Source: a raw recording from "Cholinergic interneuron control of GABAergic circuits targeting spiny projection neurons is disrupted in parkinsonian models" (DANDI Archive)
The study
The authors ask how striatal cholinergic interneurons, which release acetylcholine, act through GABAergic interneurons on spiny projection neurons, and compare healthy mice with Parkinson's disease models.

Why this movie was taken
It is one of many repeated trials, in control and model mice, made to measure electrically evoked acetylcholine release. This is a control, a male C57BL/6 mouse (mouse 1, slice 2, field 3, trial 3). A live 280 µm sagittal slice of striatum is imaged by two-photon microscopy. GRAB-ACh3.0 is a membrane sensor that brightens when it binds extracellular acetylcholine. Left: fluorescence, fixed contrast. Right: dF/F against the 3 s before the pulse, -20% (black) to +150% (white). The field is a disc 50 µm across (0.13 µm per displayed pixel); black corners and the central dot are unscanned. The clip has 185 frames, about 0.05 s apart, 0 to 9.453 s. One electrical pulse is logged at 4.95 s, from a bipolar electrode outside the field. Frames are smoothed in space and over 3 frames in time, which blurs fast onsets; fine flicker is photon noise. Motion and bleaching are not corrected. The drug condition, if any, of this trial is not stated.

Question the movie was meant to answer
Does the sensor signal change around the electrical pulse in control striatum, and if so, how much, where and for how long?

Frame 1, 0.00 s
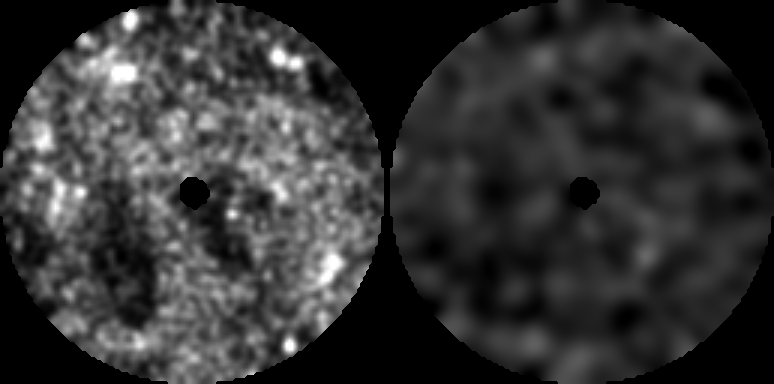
The striatal neuropil is at rest, about 5 s before the pulse. Cholinergic interneurons are only 1-2% of striatal neurons, but their axons branch so densely that almost any 50 µm patch should contain many release sites. From other work, these cells fire spontaneously even in slices, acetylcholinesterase quickly breaks down the acetylcholine they release, and muscarinic autoreceptors restrain further release (PMC6587740). Nicotinic receptors on GABAergic interneurons let this signal reach spiny projection neurons indirectly.

GRAB-ACh3.0, built on a muscarinic receptor, reports acetylcholine outside the membranes carrying it. Here it labels a fine, nearly continuous mesh, as expected of packed dendrites, axons and other thin processes. The elongated dark gaps, up to roughly 10 µm wide, are probably cell bodies, vessels or fibre bundles lacking surface sensor; the few intense spots may be sensor-rich membrane or autofluorescent deposits.

The whole field starts about 7% above the level it has just before the pulse, with weak patches on top that photon noise can explain. Other control trials also start 4-10% high, so the offset more likely reflects fresh, unbleached sensor at the start of scanning than a release event, although a higher acetylcholine tone would look the same. Steady tone would be absorbed into the baseline. The pulse will test how much acetylcholine the local axons can release when driven together, and how fast the tissue clears it.

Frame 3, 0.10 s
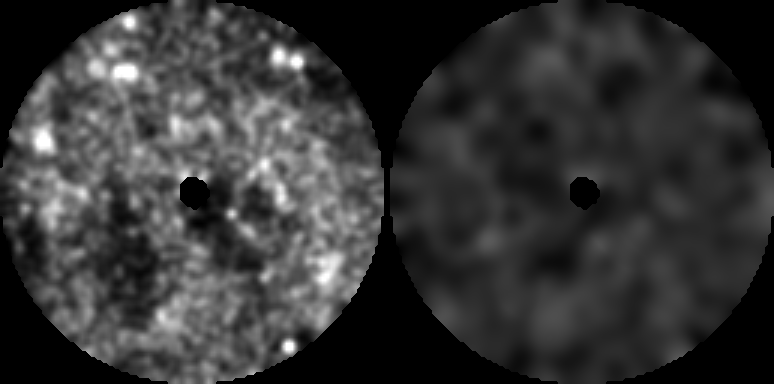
The striatal neuropil stays at rest, with no visible change in extracellular acetylcholine over this tenth of a second. The faint dF/F patches rearrange from frame to frame instead of growing or spreading from a fixed place, while the sensor-rich spots and the dark, sensor-poor gaps stay where they were. This supports the earlier reading that the patches are photon noise, not active release sites.

Sensor kinetics point the same way. In other work, GRAB-ACh3.0 takes several tenths of a second or longer to dim after acetylcholine is removed, so a real release event should leave a glow lasting many frames. Patches that vanish within 0.05-0.1 s are too brief for that. Cholinergic axons may still be firing spontaneously, but any release is either too small or sparse to rise above the noise, or steady enough to be hidden in the baseline.

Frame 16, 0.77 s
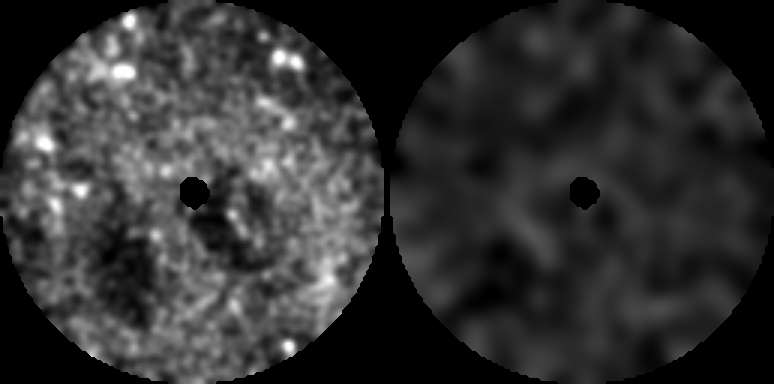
The striatal neuropil remains at rest through another two-thirds of a second, with no lasting or spreading rise in extracellular acetylcholine. What does change is the whole field, which dims from about 9% to 4-5% above its pre-pulse level. Other control trials also dim in their first second or two, so this is probably early bleaching under the scanning laser, not a fall in acetylcholine.

In other work, cholinergic interneurons pace themselves at roughly 2-10 spikes per second without synaptic input (PMC6587740), so some axons crossing this field have probably fired by now. If so, their release leaves no clear mark. Spikes from unsynchronised cells each recruit few release sites here, acetylcholinesterase removes the transmitter quickly, and the overlapping small pulses may blend into a steady tone.

The faint streak at 0.77 s, beside the large sensor-poor gap, is no stronger than earlier patches that faded, so it is not evidence of an active axon. The darkest dF/F patches fall in or near that gap, where little sensor means few photons and a noisier ratio; they need not mean a local fall in acetylcholine.

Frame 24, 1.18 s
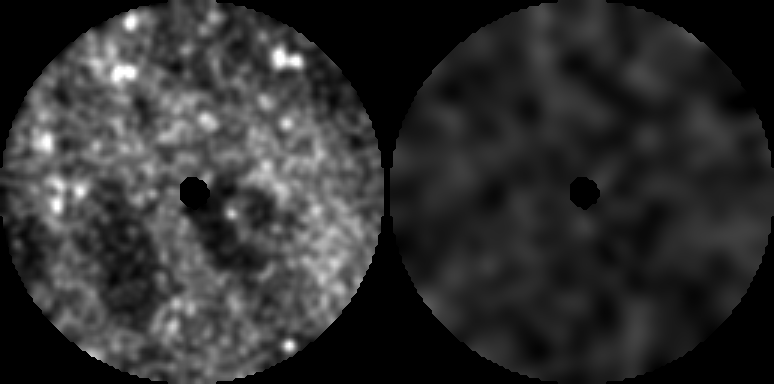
The striatal neuropil is still at rest, and extracellular acetylcholine shows no release event anywhere in the field. The faint streak seen at 0.77 s has faded by 0.87 s, faster than GRAB-ACh3.0 would be expected to dim after real release, so it was probably noise. Later weak patches come and go at other places in the same way.

The field as a whole sinks to about 1.5% above its pre-pulse level by 0.92 s and is back near 3% at 1.18 s. These swings of one or two percent ride on the early dimming and hardly exceed the noise, so the cholinergic axons here show no sign of firing together or pausing together. In living animals, thalamic, cortical and dopamine inputs help cholinergic interneurons burst and pause in near synchrony. Slicing cuts many of those connections, so the surviving cells probably fire mostly out of step. That would leave only a low, steady acetylcholine tone, which dF/F cannot show.

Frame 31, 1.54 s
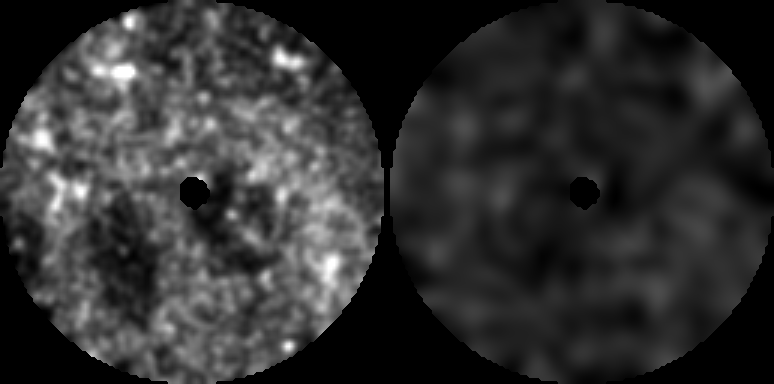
The striatal neuropil stays at rest, with no sustained change in extracellular acetylcholine. A weak dF/F patch below the unscanned centre at 1.23-1.28 s is gone by 1.34 s, and another near the upper right edge at 1.44-1.54 s stays faint and shifts. The three-frame smoothing can stretch noise over this long, so neither is evidence of local release.

These frames precede the baseline window, which starts near 1.95 s, and the field sits about 3% above that reference. It has lost more than half of its starting excess, as expected if the easily bleached sensor goes first. A slow fall in tonic acetylcholine could add to this and cannot be separated from bleaching here.

Right of centre, a brighter rim surrounds a gap about 5 µm wide through most of the interval. It is probably a small cell body or thick process cut across, with sensor in or against its membrane and a sensor-poor interior.

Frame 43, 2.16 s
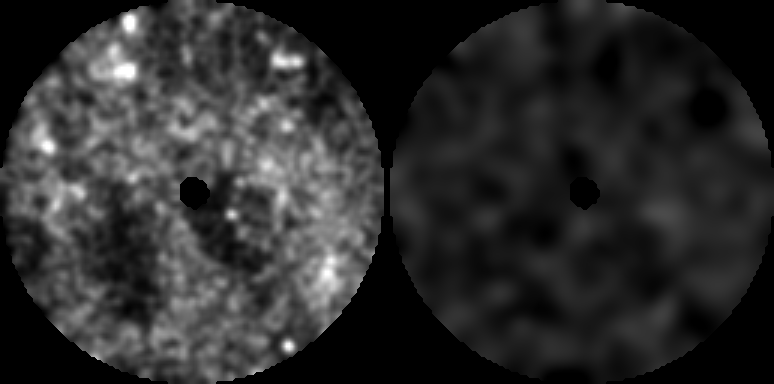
The striatal neuropil is still at rest, and extracellular acetylcholine shows no release event as the 3 s baseline window opens near 1.95 s. The early dimming is levelling off: the field falls from about 3.5% at 1.54 s to within 1% of its pre-pulse level by 1.95-2.16 s. The reference against which the evoked response will be measured therefore starts from a quiet, nearly steady state.

The clearest departures are local dips: one along the sensor-poor gap right of centre at 1.64-1.75 s, and a round one near the upper right edge at 2.16 s. The second lies in dim neuropil outside the large gaps, so low photon counts can produce dips there too. A real local loss of acetylcholine is unlikely. Diffusion from surrounding release sites would blur such a sharp hole, and GRAB-ACh3.0 would probably dim more gradually.

The rimmed, sensor-poor profile right of centre is still recognisable, which supports its being a stable cell body or thick process, and suggests the tissue has barely moved.

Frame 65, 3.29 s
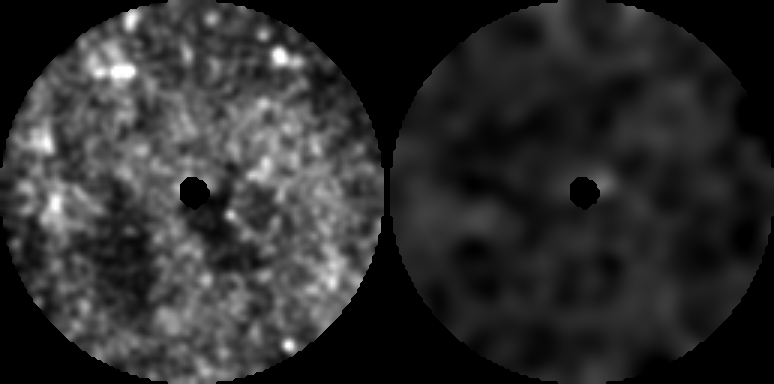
The striatal neuropil stays at rest for another second, with no lasting or field-wide rise in extracellular acetylcholine. The round dip near the upper right edge at 2.16 s is gone by 2.36 s, which supports reading it as noise and not local loss of transmitter.

At 3.29 s a small dF/F patch, a few micrometres across, appears beside the unscanned centre, where nothing stood out at 3.08 s. It could be spontaneous release from a nearby cholinergic varicosity, but it borders the sensor-poor gap, where a dim baseline exaggerates fluctuations. If it is acetylcholine, the slow sensor should keep it glowing for several more frames.

This is logged as the third trial in this field, and the field mean now stays within about 1% of its reference. The dimming of the first two seconds has nearly ended; because it resembles that of other control trials, it need not be acetylcholine left from an earlier pulse. Acetylcholinesterase and diffusion have probably cleared any such acetylcholine. This does not show that the terminals' releasable vesicles and autoreceptor control have fully recovered.

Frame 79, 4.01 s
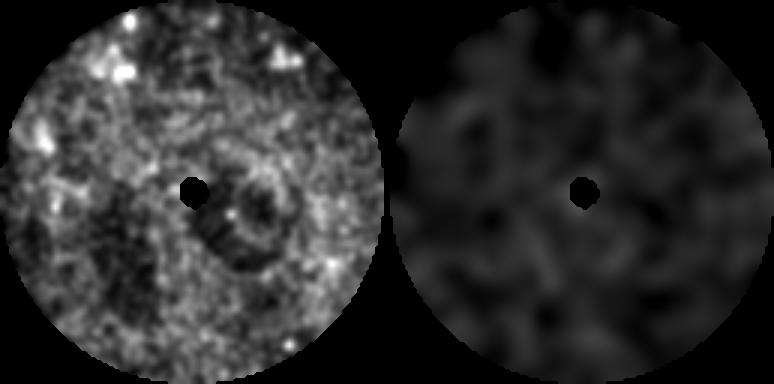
The striatal neuropil remains at rest less than a second before the pulse, with no sustained or field-wide rise in extracellular acetylcholine. The small patch beside the unscanned centre at 3.29 s halves by 3.39 s and is gone by 3.54 s. Real release should have left GRAB-ACh3.0 glowing longer, so this was probably noise, although a very small, brief event cannot be excluded. The sharp dip in the neighbouring sensor-poor gap at 3.39 s also vanishes by 3.54 s, too brief to suggest a local loss of acetylcholine.

The rimmed profile right of centre stands out well at 4.01 s, with a dark crescent along its lower side. Averaged over time, both have been there, in the same place, since the trial began. The ring may be a small cell body or process beside a second sensor-poor structure, such as a curved capillary. Alternatively, ring and crescent could be one larger cell body with some sensor held in internal membrane around its nucleus. The dF/F map shows no matching change, so the sharper outline in this frame is a lucky draw of photon noise, not acetylcholine binding.

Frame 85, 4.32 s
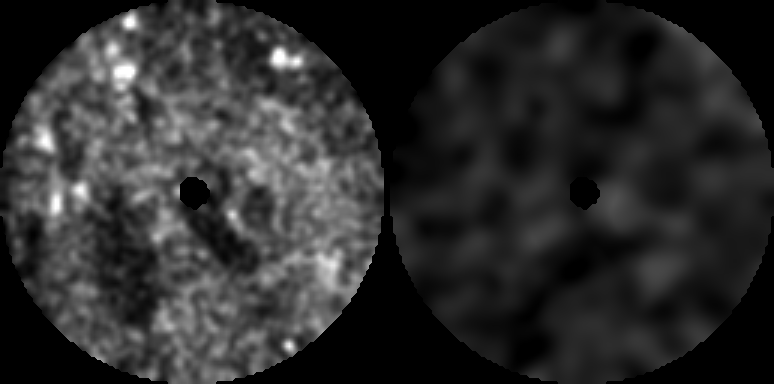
The striatal neuropil remains at rest about 0.6 s before the pulse, with no sustained or field-wide rise in extracellular acetylcholine. Two weak patches left of the unscanned centre at 4.16 s largely fade by 4.26 s, too quickly for GRAB-ACh3.0 to be unbinding transmitter after clear release.

The tissue itself holds still. The crescent under the rimmed profile and the sensor-rich spots near the upper left edge look broken or smaller in single frames, but averaged over half a second they are unchanged, and the field is displaced by less than 0.1 µm. Few photons per frame are enough to make such fine outlines flicker.

At 4.32 s one dF/F patch lies beside the centre and another near the crescent, with a dip between them. They border sensor-poor structures, where a dim baseline enlarges noise, so they are weak evidence for acetylcholine.

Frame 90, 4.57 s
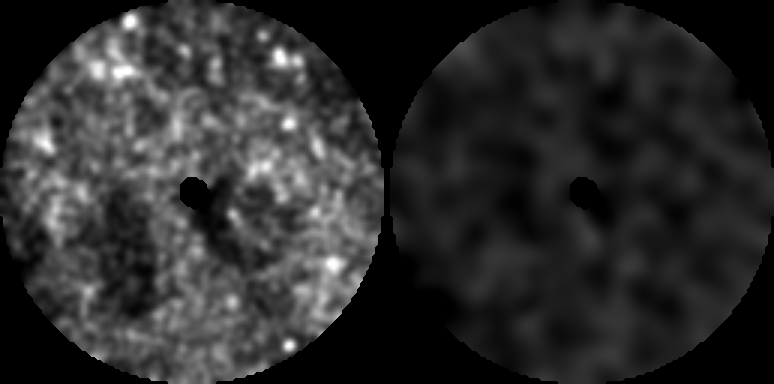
The striatal neuropil stays at rest about 0.4 s before the pulse, with no field-wide rise in extracellular acetylcholine; the field mean stays within 1% of its reference. The two dF/F patches at 4.32 s are largely gone by 4.42 s, which supports noise over release.

A thin dF/F streak lasts from 4.47 to 4.57 s along the lower-left border of the central sensor-poor gap, with a dip on the opposite side. Its life matches the three-frame smoothing, and both borders lie in dim tissue, so it is most simply noise. The sensor-rich spots and the crescent below the rimmed profile vary from frame to frame around a fixed outline, so membranes are not moving through the optical section. The quiet, stable field makes a fair starting point: evoked release should lift the mean of many neighbouring patches of neuropil together, for longer than the smoothing can explain.

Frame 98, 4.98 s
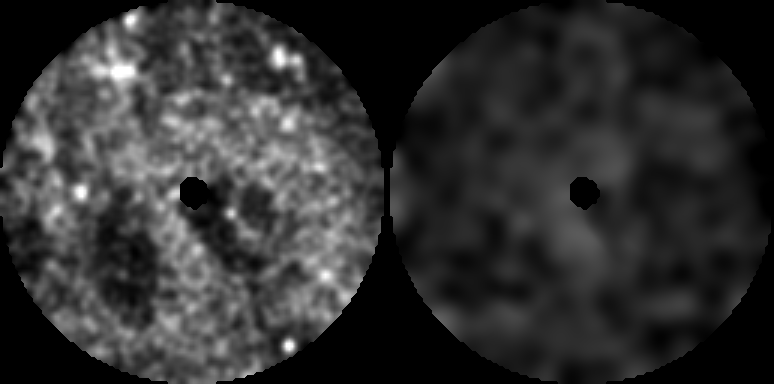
The striatal neuropil begins to release acetylcholine in response to the pulse. Until 4.83 s it stays at rest: the small dF/F patch beside the centre at 4.73 s fades within 0.1 s. The field mean then climbs to about 3% at 4.93 s and 4% at 4.98 s, roughly seven times its pre-pulse scatter. Three-frame smoothing carries post-pulse signal into 4.88-4.93 s, and four other control trials show the same slightly early onset.

The rise is uneven. Neuropil within about 9 µm of the centre is up by some 16%, and a patch along the lower-left side of the central sensor-poor gap by nearly 40%, while the outer field has hardly changed. Part of this centre-first pattern is probably the order of scanning, because other control trials also brighten at the centre one frame before the edge. Movement is an unlikely cause, since the tissue is displaced by less than 0.1 µm.

The pulse probably depolarises cut and intact cholinergic axons, opening calcium channels and releasing vesicles within milliseconds; GRAB-ACh3.0 then follows more slowly. In the other control trials the signal is already at 20-70% by now, so few axons, or few vesicles, seem to be recruited here.

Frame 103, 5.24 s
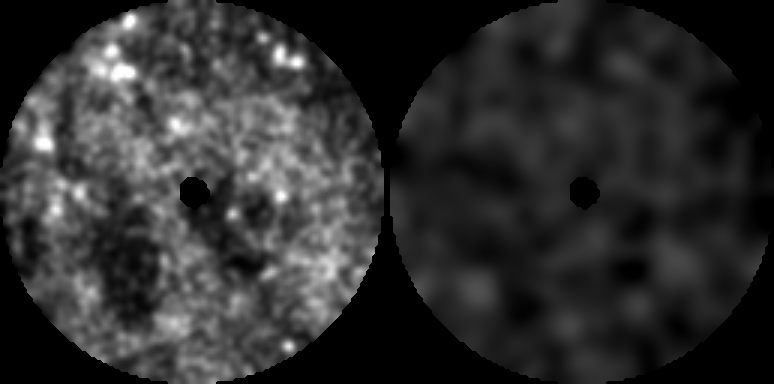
The striatal neuropil gives a weak but real acetylcholine response, which peaks in this interval. The field mean stays 4-5% above its pre-pulse level from 4.98 to 5.19 s, peaks near 5.14 s and is down to 2-2.5% at 5.24 s. A plateau of several frames outlasts the smoothing, and nothing before the pulse matches it once the early dimming is allowed for. By eye the rise seems to break up because photon noise in each small patch is larger than the response.

The response is patchy. It forms a loose band running above and below the unscanned centre, and averages about 10% within 9 µm of the centre, 5% at 9-17 µm and under 2% farther out. The patch beside the central gap falls smoothly from nearly 40% to 6%, while neuropil at middle distance reaches its own maximum near 5.14 s. The largest sensor-poor gap does not brighten, as expected if the signal comes from sensor on neuropil membranes.

In four other control trials the mean peaks at about 25-80% near 5.03 s, and in the strong ones the edge responds nearly as much as the centre. Here probably only some local axons were driven. In other slice work, recruitment of cholinergic neuropil falls off over about 200 µm from a bipolar electrode (PMC10611775). Depressed release or a partly effective drug could also shrink it; a complete block of axon firing or of the sensor is unlikely.

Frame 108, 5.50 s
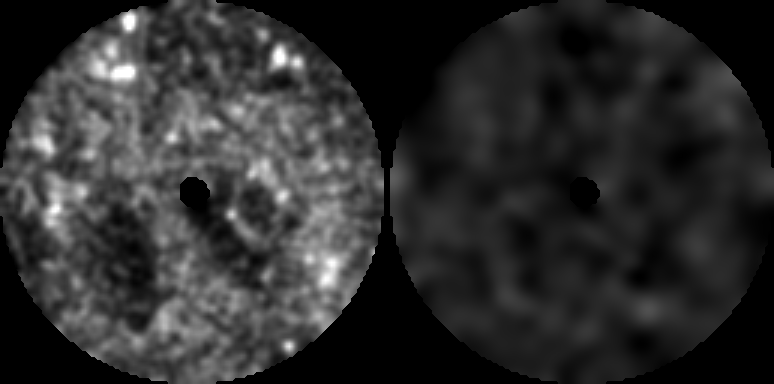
The striatal neuropil clears the small evoked acetylcholine signal. The field mean falls from 2-2.5% at 5.24 s to under 1% by 5.39 s and is within 0.5% of its pre-pulse level at 5.50 s, 0.55 s after the pulse. The response has therefore lasted about 0.4-0.5 s. Other control trials fall to a fifth of their peak over about 0.3-0.9 s, so this decline is ordinary in speed even though the peak was small. Acetylcholinesterase and diffusion remove the transmitter, and unbinding from GRAB-ACh3.0 adds to the visible decay; in other striatal slices, inhibiting the enzyme prolongs this sensor's evoked signal (PMC13449880). There is no clear field-wide dip afterwards, so nothing shows that the pulse paused the cholinergic interneurons enough to lower a measurable tone.

A thin, sensor-bearing process, probably a dendrite or axon, is easiest to trace near the upper edge at 5.34-5.45 s. It is also faintly present in averages from before the pulse, so it is a fixed part of the tissue and not newly arrived in focus. The ring right of centre likewise keeps its place.

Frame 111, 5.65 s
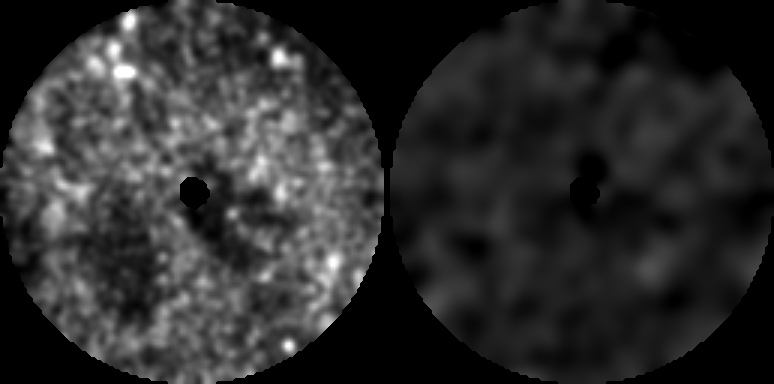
The striatal neuropil is back at its pre-pulse level 0.7 s after the pulse, with the evoked acetylcholine signal over and no delayed wave behind it. The field mean is within 0.5% of its reference and the weak patches keep rearranging. The lower-right one, faint at 5.60 s and stronger at 5.65 s, is no stronger than earlier noise. In other slice work, co-stimulated dopamine axons can pause cholinergic interneurons, with excitation following at about 0.4-0.6 s (PMC6587740). Neither a clear field-wide dip nor a rebound is visible, though weak changes in tone could be missed, especially after so small a response.

The ring right of centre looks broken at 5.60-5.65 s and a sharp dF/F dip sits above the centre, where the sensor-poor gap begins. The tissue is not measurably displaced and the averaged outline of ring and gap is unchanged, so photon noise in dim tissue explains both better than a change of focus or a local fall in acetylcholine.

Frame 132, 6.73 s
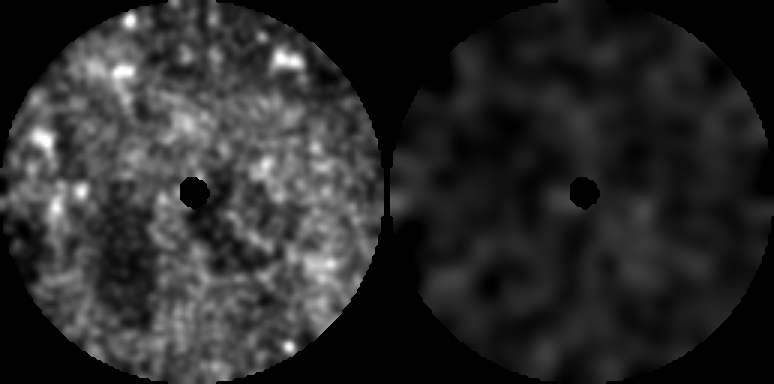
The striatal neuropil rests again 1.8 s after the pulse, with no second or delayed acetylcholine wave. Weak dF/F patches around the large sensor-poor gap keep changing place between 5.86 and 6.73 s. The field mean drifts down to about 2% below its pre-pulse level, continuing a loss of roughly 0.5% per second. Other control trials lose 0.3-0.6% per second too, so this is probably bleaching and not a lasting pause in acetylcholine release.

The small surge around the pulse could have reached nicotinic receptors on nearby GABAergic interneurons, but this sensor does not report whether they fired. With so few sites responding, any effect on spiny projection neurons in this field was probably weak.

The ring right of centre remains where it was, and at 6.37 s a dark crescent and a thin outer rim curve around its lower side. This nested outline is compatible with one cell body, with sensor at its surface and around its nucleus, although a small profile beside a curved vessel or neighbouring processes could look similar.

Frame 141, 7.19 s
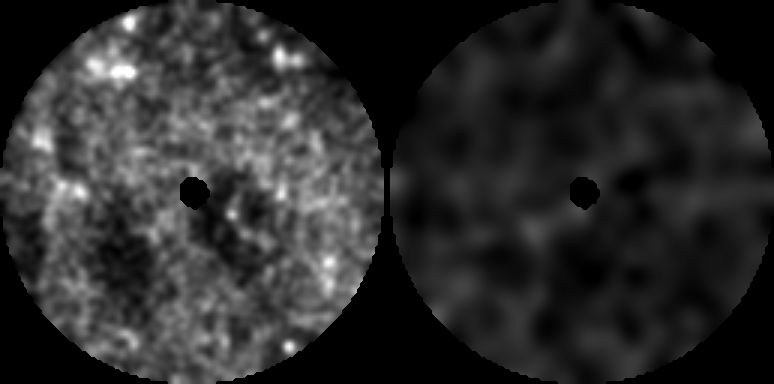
The striatal neuropil stays at rest 2.2 s after the pulse. Weak dF/F patches keep rearranging, and the faint ones left of and below the unscanned centre at 7.09 and 7.19 s are no stronger than before the pulse. The field mean touches its pre-pulse level near 7.04 s and drops back to about 2% below it by 7.14 s. That brief swing is little larger than the noise and too short for a clear release event.

The sensor-labelled mesh remains visible, and the response to the pulse showed that at least some of this sensor binds acetylcholine, so missing sensor is an unlikely explanation for the quiet. Whether the sensor was fully responsive would need applied acetylcholine or a stronger pulse.

The profile right of centre has a dark, round interior with a sensor-rich point on its rim beside the central gap. Averages show this point in the same place since the trial began, without a matching dF/F rise, so it is more likely a membrane fold, sensor cluster or autofluorescent grain than a releasing varicosity. Changes in the rim and in the upper-left spots from frame to frame fit photon noise.

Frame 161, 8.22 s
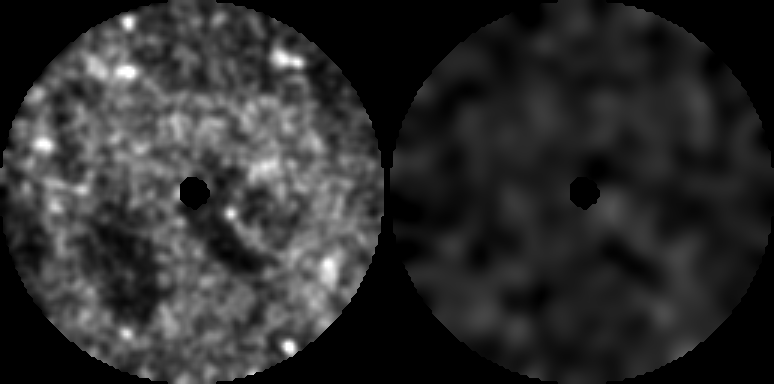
The striatal neuropil is quiet for most of this interval, about 1-3% below its pre-pulse level, as expected from slow bleaching. A small dF/F patch beside the unscanned centre at 7.55 s is gone by 7.71 s, and another to its left at 7.71 s is gone by 7.86 s, both too brief for GRAB-ACh3.0 releasing bound transmitter.

Near the end the whole field brightens slightly: it climbs from 8.07 s to about 3% above its falling trend at 8.22 s, half the size of the evoked response. Separate sets of patches across the field rise together, so this could be a small spontaneous release by several cholinergic axons. A fluctuation in laser power or chance could do the same, and a single event this small cannot decide between them.

At 8.22 s a narrow dip follows the lower arm of the central sensor-poor gap. It lies in dim tissue, where noise is largest, so it need not mean local loss of acetylcholine. The sensor-rich point on the neighbouring ring remains, without a lasting dF/F rise, which supports its being a fixed structure and not a releasing varicosity.

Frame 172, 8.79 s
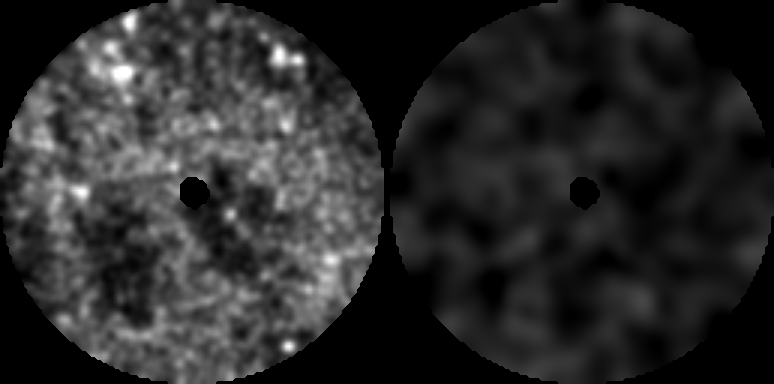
The striatal neuropil settles again 3.8 s after the pulse. The slight field-wide brightening at 8.22 s is mostly gone by 8.32 s, and by 8.79 s the mean is about 3% below its pre-pulse level, on the slow bleaching trend. If that brightening was spontaneous acetylcholine, it was cleared at least as fast as the evoked signal; its briefness also leaves room for noise.

A dF/F patch below the unscanned centre at 8.48-8.63 s is nearly gone by 8.73 s and is no stronger than earlier noise beside the sensor-poor gap, so it is not clear release. In other slice work, pauses and rebounds of cholinergic interneurons mostly play out within a second or two, so a late network response is increasingly unlikely. Ongoing unsynchronised firing could still maintain a steady tone hidden in the baseline.

The dip along the central gap's lower arm at 8.22 s is gone by 8.32 s although the gap stays dark, which marks it as noise. The neighbouring ring and the sensor-rich spots vary from frame to frame around a fixed outline, so the tissue appears stable.

